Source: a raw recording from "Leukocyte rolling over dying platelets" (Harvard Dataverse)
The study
Leukocytes are perfused over platelet monolayers, dying or healthy, at different shear rates to assess binding kinetics and interaction strength.

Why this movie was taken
It is one recording of a collection made for that comparison, and was not selected for what it shows. The platelets here are probably dying, but this is inferred from their staining. Species, leukocyte subtype, dyes, treatment and shear rate are not recorded. Left panel: magenta is TRITC (labelled leukocytes, inferred; largely out of focus), green is FITC (platelet layer, inferred; possibly a surface label such as annexin V, not stated). Right panel: DIC of the same field, taken only at every 10th time point starting with the first and held in between, so its pauses and jumps are not cell behaviour. Channels were taken one after another, so moving cells are offset between panels. Flow is inferred to run bottom to top. There are 41 consecutive frames; frame interval, duration, flow onset and pixel size are unknown (a leukocyte is about 24 pixels across). Focus varies. Panels are downscaled with fixed contrast per channel; two final time points without signal were removed.

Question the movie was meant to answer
How do perfused leukocytes interact with the platelet-covered surface under flow, and does this change during the recording?

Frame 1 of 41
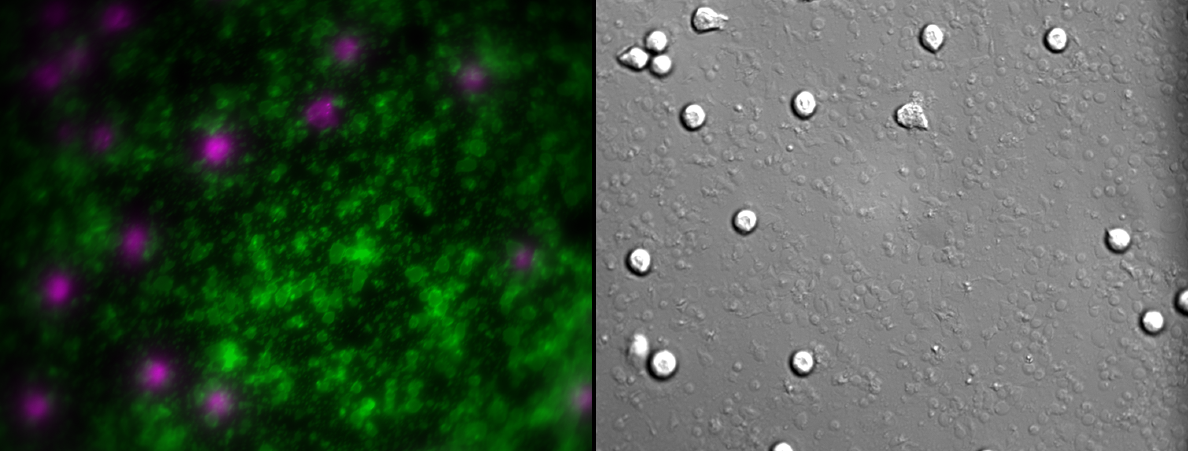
The system is a layer of surface-bound platelets with leukocytes perfused across it. In a vessel, leukocytes are captured when P-selectin on activated platelets binds PSGL-1, through bonds that form and break fast enough to allow rolling. Integrins such as Mac-1, binding platelet GPIb or fibrin(ogen), can then arrest and spread the cell. Dying platelets typically expose phosphatidylserine, balloon and shed vesicles, which may change how well they capture and hold leukocytes under shear. That is what the experiment tests.

Here the platelets form a dense but uneven carpet. Many are FITC-positive rounded discs or rings, matched by thin, flat outlines in DIC, with fine FITC-positive grains between them. This suits ballooned, dying platelets with fragments or vesicles, although the stain's identity is unstated.

More than a dozen leukocytes lie over the layer. Most are round, as expected of rolling or loosely held cells, and a few cluster together. Two are irregular and drawn out, suggesting firmer adhesion. Many round cells sit at different positions in the sequentially taken channels, by varying amounts, whereas the irregular granular cell nearly coincides. That hints at slow movement beside arrest, but later frames must confirm it.

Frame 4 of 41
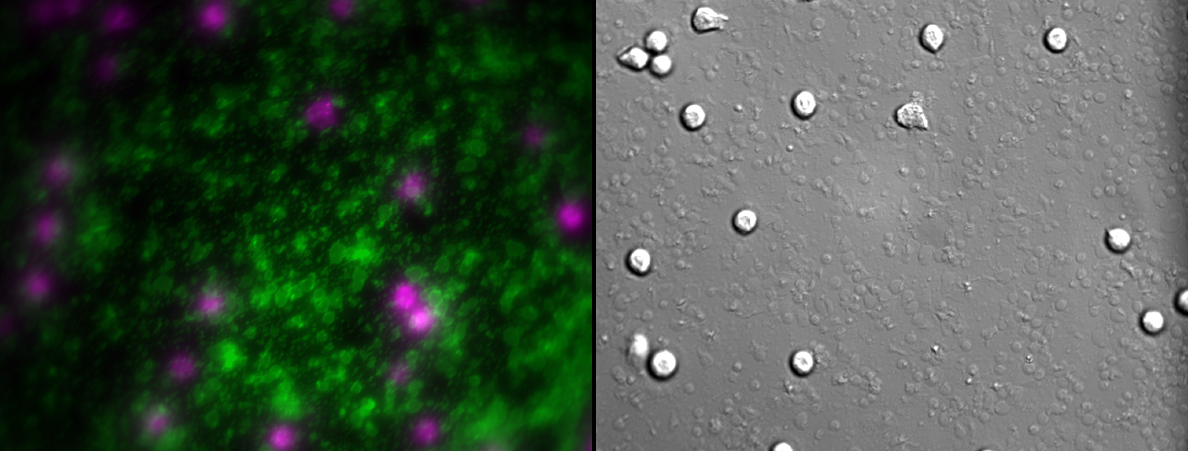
The leukocytes are now seen to fall into two states on the platelet layer: most travel downstream at very different speeds, while a few hold fast. The irregular granular cell and the drawn-out cell near the downstream edge both stay in place, supporting the earlier reading of firm adhesion, probably through integrins. Most round cells advance with the inferred flow, some by less than a cell diameter per frame and others by several, while new cells enter from upstream.

Some round cells move several diameters and then only a fraction of one. That looks like the stop-and-go of selectin–PSGL-1 bonds forming and breaking, but cells at separate sites shorten their steps at the same moment, just after the DIC acquisition, so a longer first interval is the simpler explanation. In a close pair, by contrast, one cell appears to overtake and leave its partner behind, so probably bond number, rather than local flow, sets each cell's speed. The fastest may be only briefly tethered or drifting close to the surface.

A few moving leukocytes also carry strong FITC signal, while the brightest TRITC cell carries almost none. Bleed-through is therefore unlikely; attached platelet material or labelling of the leukocyte itself is likelier. The platelet layer itself stays put under this traffic.

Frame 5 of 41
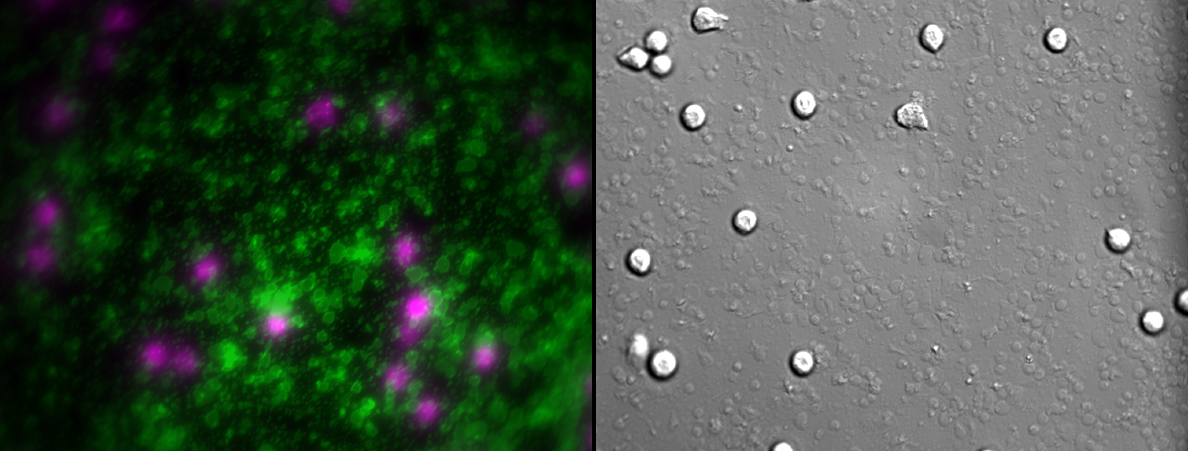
The leukocytes remain split between arrest and downstream travel, and the moving cells still differ widely in speed over the same platelet layer. The irregular granular cell again holds its place, as firm adhesion predicts. In the bright close pair, the leading cell appears to advance by about two cell diameters while its partner moves less than half of one, so they separate. Neighbours this close feel nearly the same shear, which supports the view that each cell's own bonds set its speed, through bond number, ligand density or local platelet patches.

Another leukocyte covers between four and five diameters, which suggests weak or brief tethering, though its identity across such a step is less certain. A diffuse FITC glow lies just downstream of it, where the earlier frame showed only dimmer platelets, and a second travelling cell has a similar glow. This signal probably travels with the cells and is offset by sequential imaging. The slow bright cell of the pair has more TRITC but far less FITC, so attached platelet material, or label bound by the leukocyte itself, fits better than bleed-through. The platelet carpet shows no visible loss.

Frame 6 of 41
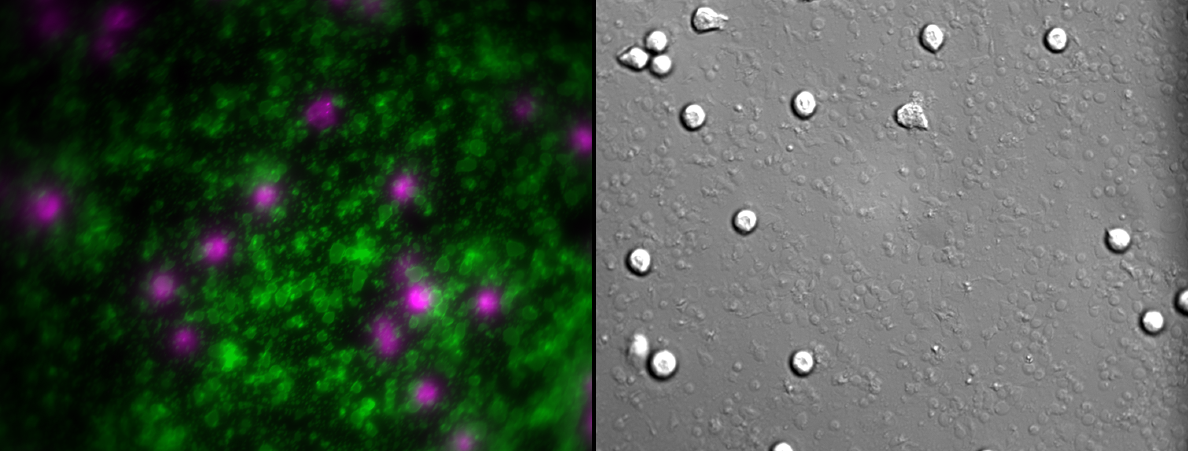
The leukocytes still range from arrest to fast travel, and the FITC glow noted earlier now moves with its cell. That leukocyte appears to jump about another five diameters with the glow again just downstream, while the platelets it left have lost the haze. The glow therefore belongs to the moving leukocyte. The bright slow cell outshines it in TRITC yet has only a trace of FITC, so carried platelet material, label bound by the leukocyte itself or autofluorescence fits better than simple bleed-through.

The bright cell of the former pair creeps about a third of a diameter, suggesting several bonds hold it, while its former partner travels about two and a half diameters. A dimmer cell just upstream seems to have passed it, since faint signal now lies on its downstream side. Another close pair separates too, one member covering over two diameters and the other about one. Differences in bonding remain the likely cause, though a dim, blurred cell could also ride slightly higher in faster flow.

The granular cell stays arrested, and the platelet carpet remains in place.

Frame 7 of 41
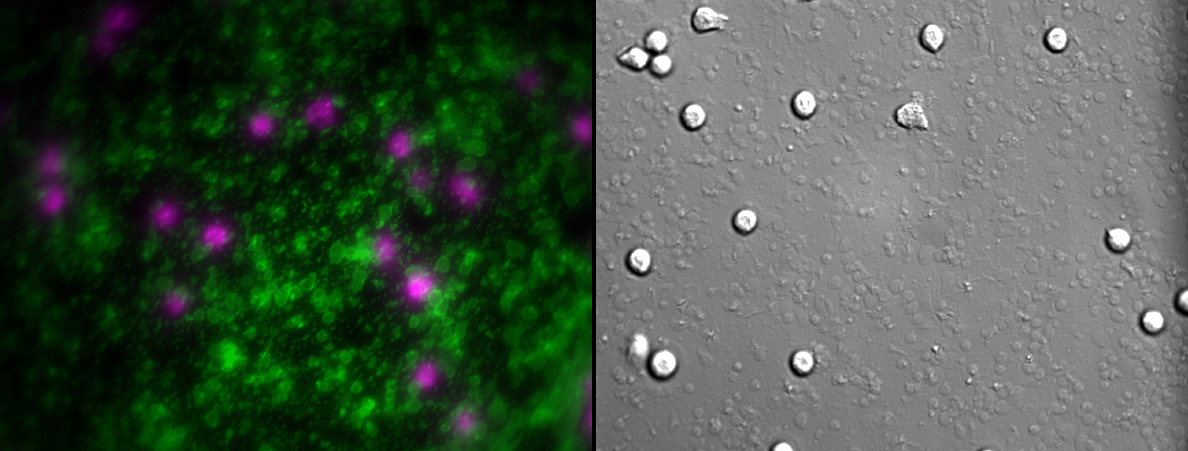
The leukocytes still roll at very different speeds, and the bright cell now looks like a steady slow roller rather than one nearing arrest. It creeps almost half a diameter, much as before, which suggests that bonds form at its leading side about as fast as they break at its trailing side. A dimmer cell just upstream appears to overtake it, travelling more than three diameters, while the faint signal that lay just ahead of it has probably moved about as far downstream. Repeated passing along nearly the same path argues that local platelet patches alone do not set speed; ligand density, bond number or height above the surface could each differ between cells.

Other round cells advance from half a diameter to more than four. The fastest of these carries its own broad FITC haze, displaced downstream, so the moving glow is not unique to one cell. Two strongly FITC-positive leukocytes are thus among the quicker travellers, while the bright roller has little FITC; carried platelet material, or label on the leukocytes themselves, fits better than bleed-through. The granular cell stays arrested, and the platelets show no visible detachment.

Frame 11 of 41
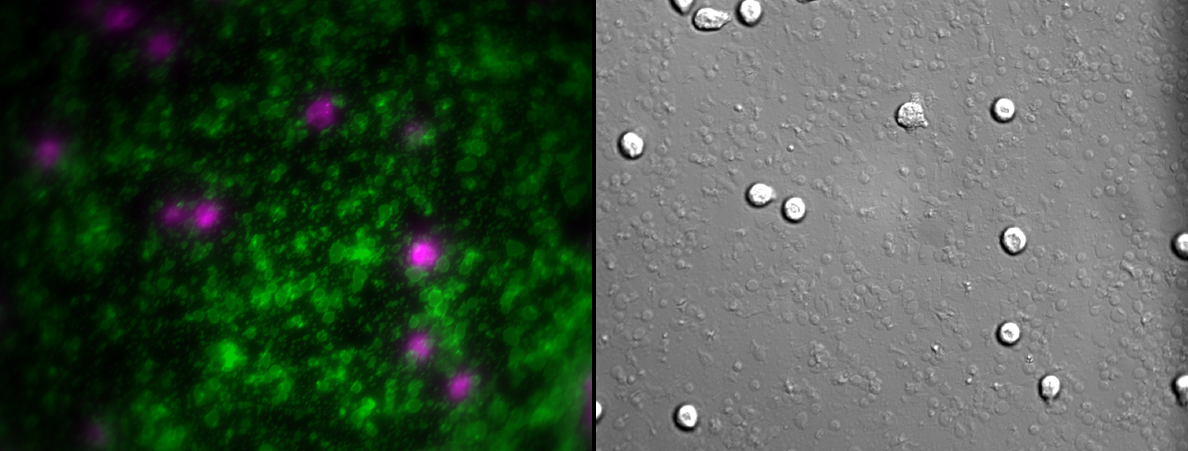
The population over the platelets shifts from fast travellers to slow rollers, as fast cells leave downstream and few replace them. The bright roller still creeps about a third of a diameter per frame, so falling shear is unlikely to explain the change; reduced delivery is more likely.

One leukocyte near the upstream edge advances more than a diameter, then nearly halts for three frames. In DIC it has a small upstream projection, possibly a tether or tail, so bonds probably caught it. Another creeps, then jumps nearly two diameters to draw level with a slower neighbour, suggesting release and recapture.

The granular and drawn-out cells stay arrested, though the latter's tail has shortened, so it is still reshaping. The cluster seen at the start has gone, so its hold was not lasting.

The leukocyte that jumps takes a FITC haze with it, although the bright roller has more than twice its TRITC signal and less FITC. This further weakens bleed-through and favours carried platelet material or label bound by the leukocyte, although autofluorescence could contribute.

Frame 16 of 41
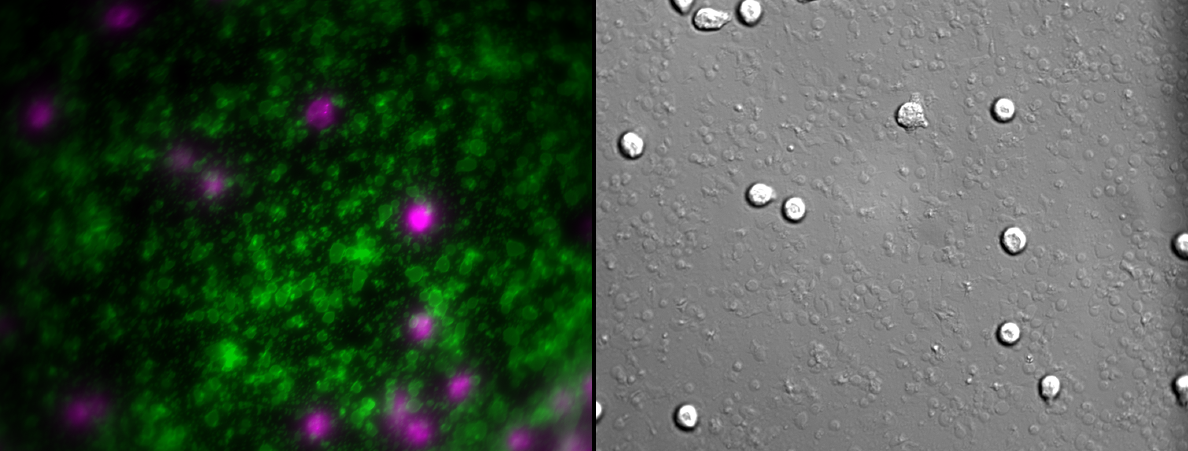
Several leukocytes slow down almost together while still in contact with the platelet layer. After one larger step, the bright roller falls from about a third of a diameter per frame to an eighth or less, the roller upstream of it nearly stops, and the former close neighbours creep. The larger first step follows a DIC acquisition, as the large steps at the start of the recording did, so a longer interval probably explains it; the shorter steps that follow last, and so are a real slowing.

Falling shear could slow cells at separate sites together, but one faint leukocyte lengthens its steps over the same frames and leaves downstream, probably after losing bonds. Strengthening bonds in the established cells therefore fit better than a general loss of flow, although one cell cannot settle it and shorter frame intervals remain possible. Several new cells enter from upstream late on, one advancing about a diameter per frame, so delivery has recovered.

The granular and drawn-out cells hold, as does a round cell with a small upstream tail. The platelets remain attached.

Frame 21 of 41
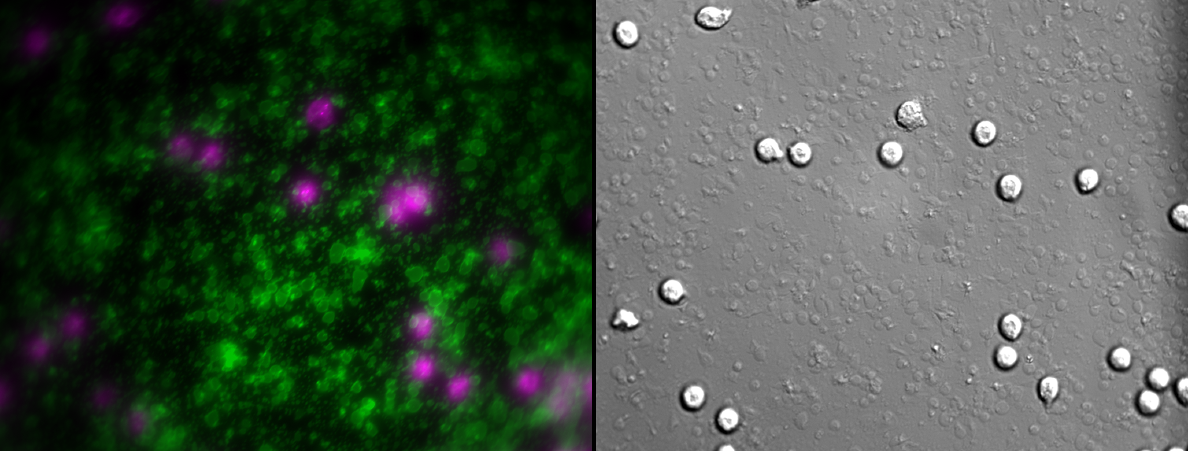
Renewed delivery brings more leukocytes onto the platelets, with about 22 now in DIC against 15 at frame 11, while the established cells stay held. The bright roller still creeps, the near-stopped roller upstream of it barely moves, and the tailed cell holds with its projection pointing upstream, like an anchoring tether.

Newcomers nevertheless travel quickly through the same area. One slows to a third of a diameter beside the near-stopped roller, then jumps more than three diameters and catches up with the bright roller; the DIC image, offset in time, shows it probably already past. This looks like transient bonding, then release. Another keeps travelling between one and nearly three diameters per frame, and a third crosses at about two diameters per frame. Such speeds beside creeping residents support bond strengthening in the resident cells over falling shear.

Another newcomer brakes from over half a diameter per frame to about a fifth just behind the near-stopped roller. A sticky platelet patch, leukocyte–leukocyte contact or flow shielding could explain this. The granular cell and platelets remain attached.

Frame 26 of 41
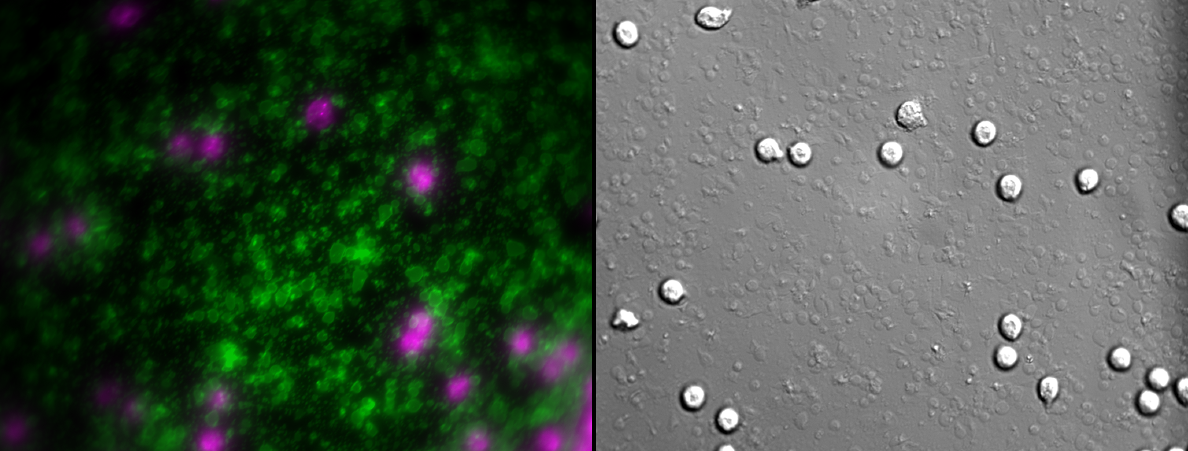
Most established leukocytes come close to a standstill on the platelets, after one larger step just after DIC acquisition. The bright roller moves over half a diameter, then barely shifts; the two most lateral cells travel more than two diameters, then shorten their steps to a third or less. Large steps also followed the earlier DIC acquisitions, so a longer interval there is the likely reason for the step, but the slow creep afterwards is real.

Flow has not failed, because one leukocyte at the side of the bright roller runs over three diameters and then, in an ordinary interval, nearly five before leaving. Another runs more than three diameters and passes beside the arrested granular cell without being caught, then exits. The newcomer that passed the bright roller has left. Fast passage beside nearly fixed cells again favours bonds strengthening in the residents over reduced shear.

The braking newcomer now presses against the near-stopped roller and slides slightly to its side, consistent with contact, shielding or shared platelet bonds. New cells still enter upstream, one moving about a diameter per frame. The tailed and granular cells hold.

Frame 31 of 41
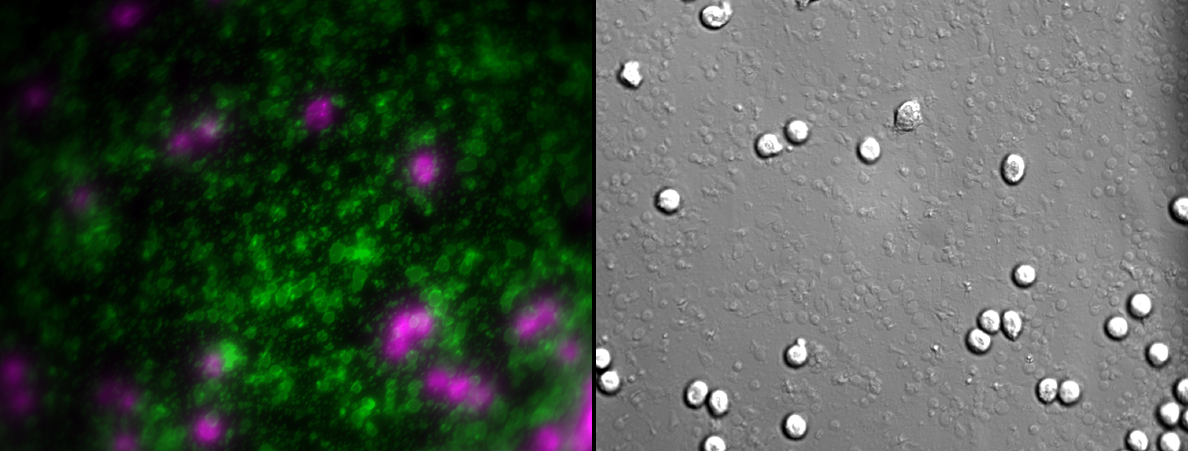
Leukocyte delivery rises again while many established cells stay nearly fixed, so contacts build up on the platelet layer: DIC shows about 29 cells, against 22 at frame 21. The bright roller creeps only about a third of a diameter in five frames, yet a neighbouring leukocyte passes between two slower cells to draw ahead. Such mixed speeds argue against reduced flow alone and favour stronger bonds in the slow cells.

Late on, a newcomer appears just upstream of the near-stopped pair and advances about a diameter to join it, making a trio. Another rolls steadily up beside the tailed cell. Capture by already adherent leukocytes is possible, as is flow shielding or shared platelet ligand. A dim leukocyte also advances, then stalls against a stationary FITC-bright clump, perhaps held by aggregated platelets.

One lateral leukocyte runs one to two diameters per frame before slowing. DIC suggests it is irregular, so an irregular outline alone does not establish the firm adhesion I inferred at the start. The granular and tailed cells hold, and the platelets remain attached.

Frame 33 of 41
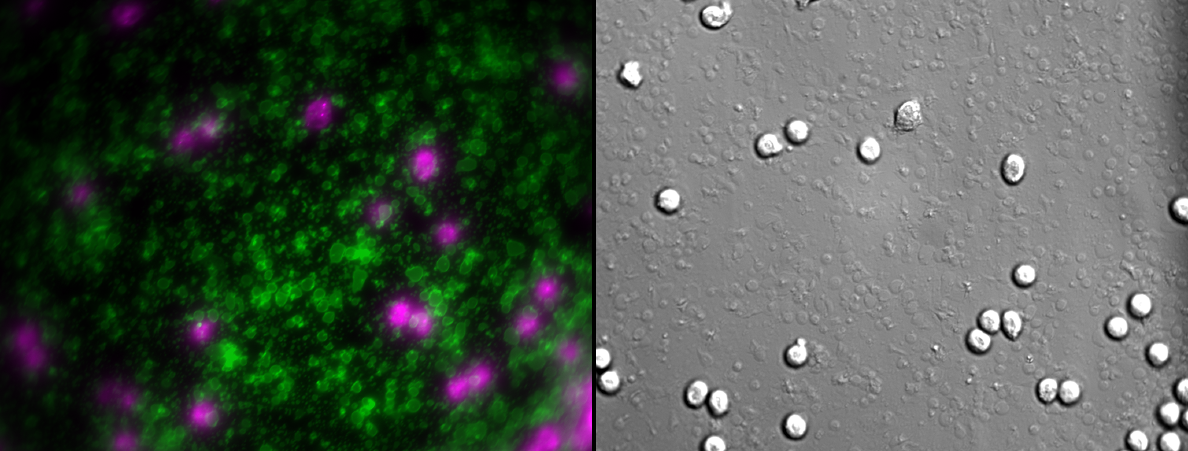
The leukocyte trio breaks up, so contact with adherent cells did not give the newcomer a lasting hold. The newcomer slides past the near-stopped pair, advancing more than two diameters and then about three, while the pair barely moves. The capture by adherent leukocytes I suggested at frame 31 was therefore transient at most. Flow shielding or a few shared platelet bonds would fit a brief delay followed by release.

Another leukocyte appears to leave two slower neighbours and jump more than five diameters across the interval after the DIC image, then advances less than one to come to rest a little upstream of the bright roller. The drop is much steeper than in other travellers, so new platelet bonds have probably caught it. The dim leukocyte also slips past its FITC-bright clump, which stays behind, so that hold was reversible too.

The newcomer does not slow after the DIC interval, although the other travellers do. Flow thus persists, and a general drop in shear cannot explain every slowdown. The bright roller creeps about half a diameter in all and the granular cell holds on an intact platelet layer.

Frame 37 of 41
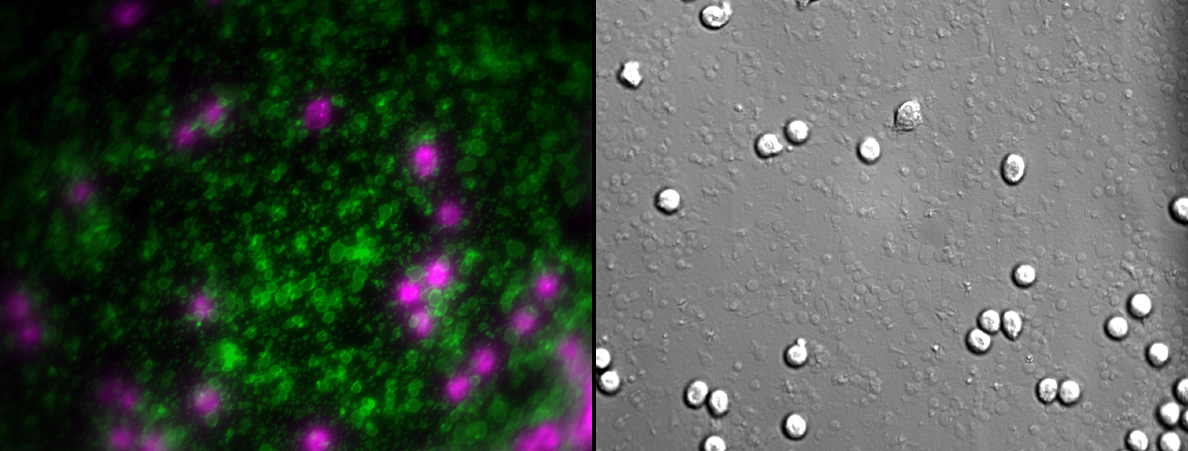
The leukocytes again show that capture on this platelet layer depends on the individual encounter. The leukocyte that ran five diameters and braked behind the bright roller now stays there, covering less than a diameter in four frames, so it has gone from fast travel to near-arrest. A new cell appears beside the upstream pair, then seems to run about two and a half diameters, skirt the near-stopped pair and brake from about two diameters per frame to half just downstream of it. It stops over large FITC-positive rings, so new bonds to ballooned platelets could be slowing it, though shelter behind its neighbours is possible. The earlier newcomer, which passed on the pair's other side, slows briefly beside the granular cell and then leaves.

The near-stopped pair also diverges. The bright, rounder member creeps forward about three-quarters of a diameter while its partner, tapered on its upstream side in the last DIC image, holds, as a trailing tether would allow. Their unequal motion shows that "near-stopped" covers slow creeping in one cell and arrest in the other.

Two other close pairs loosen slightly, the bright roller still creeps, and the granular cell and platelets stay attached. New leukocytes continue to enter.

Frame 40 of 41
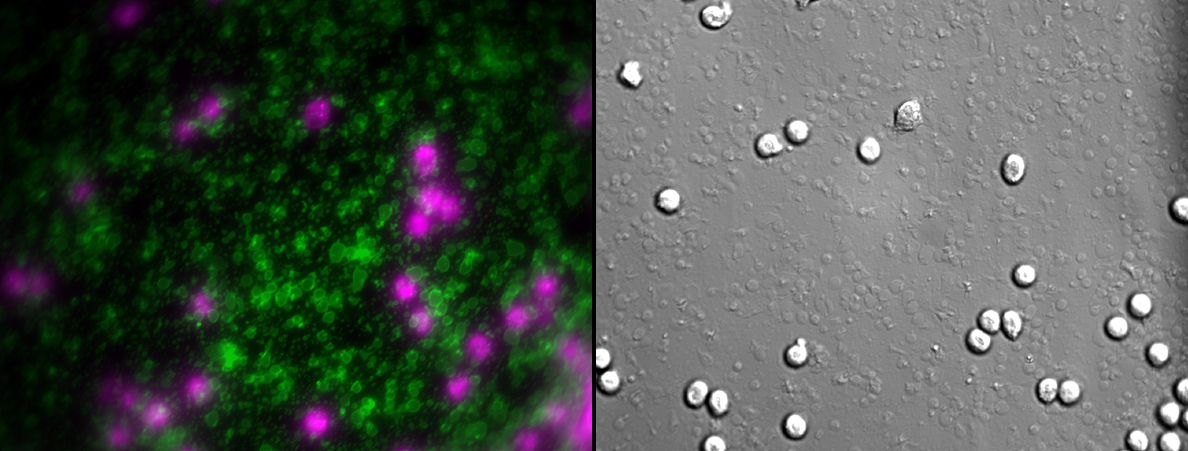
The braking newcomer does not stay captured, so the hold over the large FITC-positive rings I suggested at frame 37 was at most brief. It speeds up again, advancing about a diameter and then just over one to reach the leukocyte held a little upstream of the bright roller, while the rings stay behind. That fits a few platelet bonds breaking without tearing the platelets loose, or simply loss of its neighbours' shelter.

Another leukocyte appears beside the tapered cell, and a frame later three cells crowd together just upstream of the bright roller. Probably the first newcomer has drawn ahead by a further half diameter and the second has run about four diameters to join, although such a step leaves its identity uncertain. Since fast cells were slowed only transiently in earlier clusters, this grouping need not mean capture.

The leukocyte held upstream of the bright roller creeps only about a quarter of a diameter over three frames, and the bright roller itself hardly moves. The tapered and granular cells hold, and one member of another close pair advances most of a diameter while its partner stays. Slow creeping and arrest thus persist beside fresh traffic.

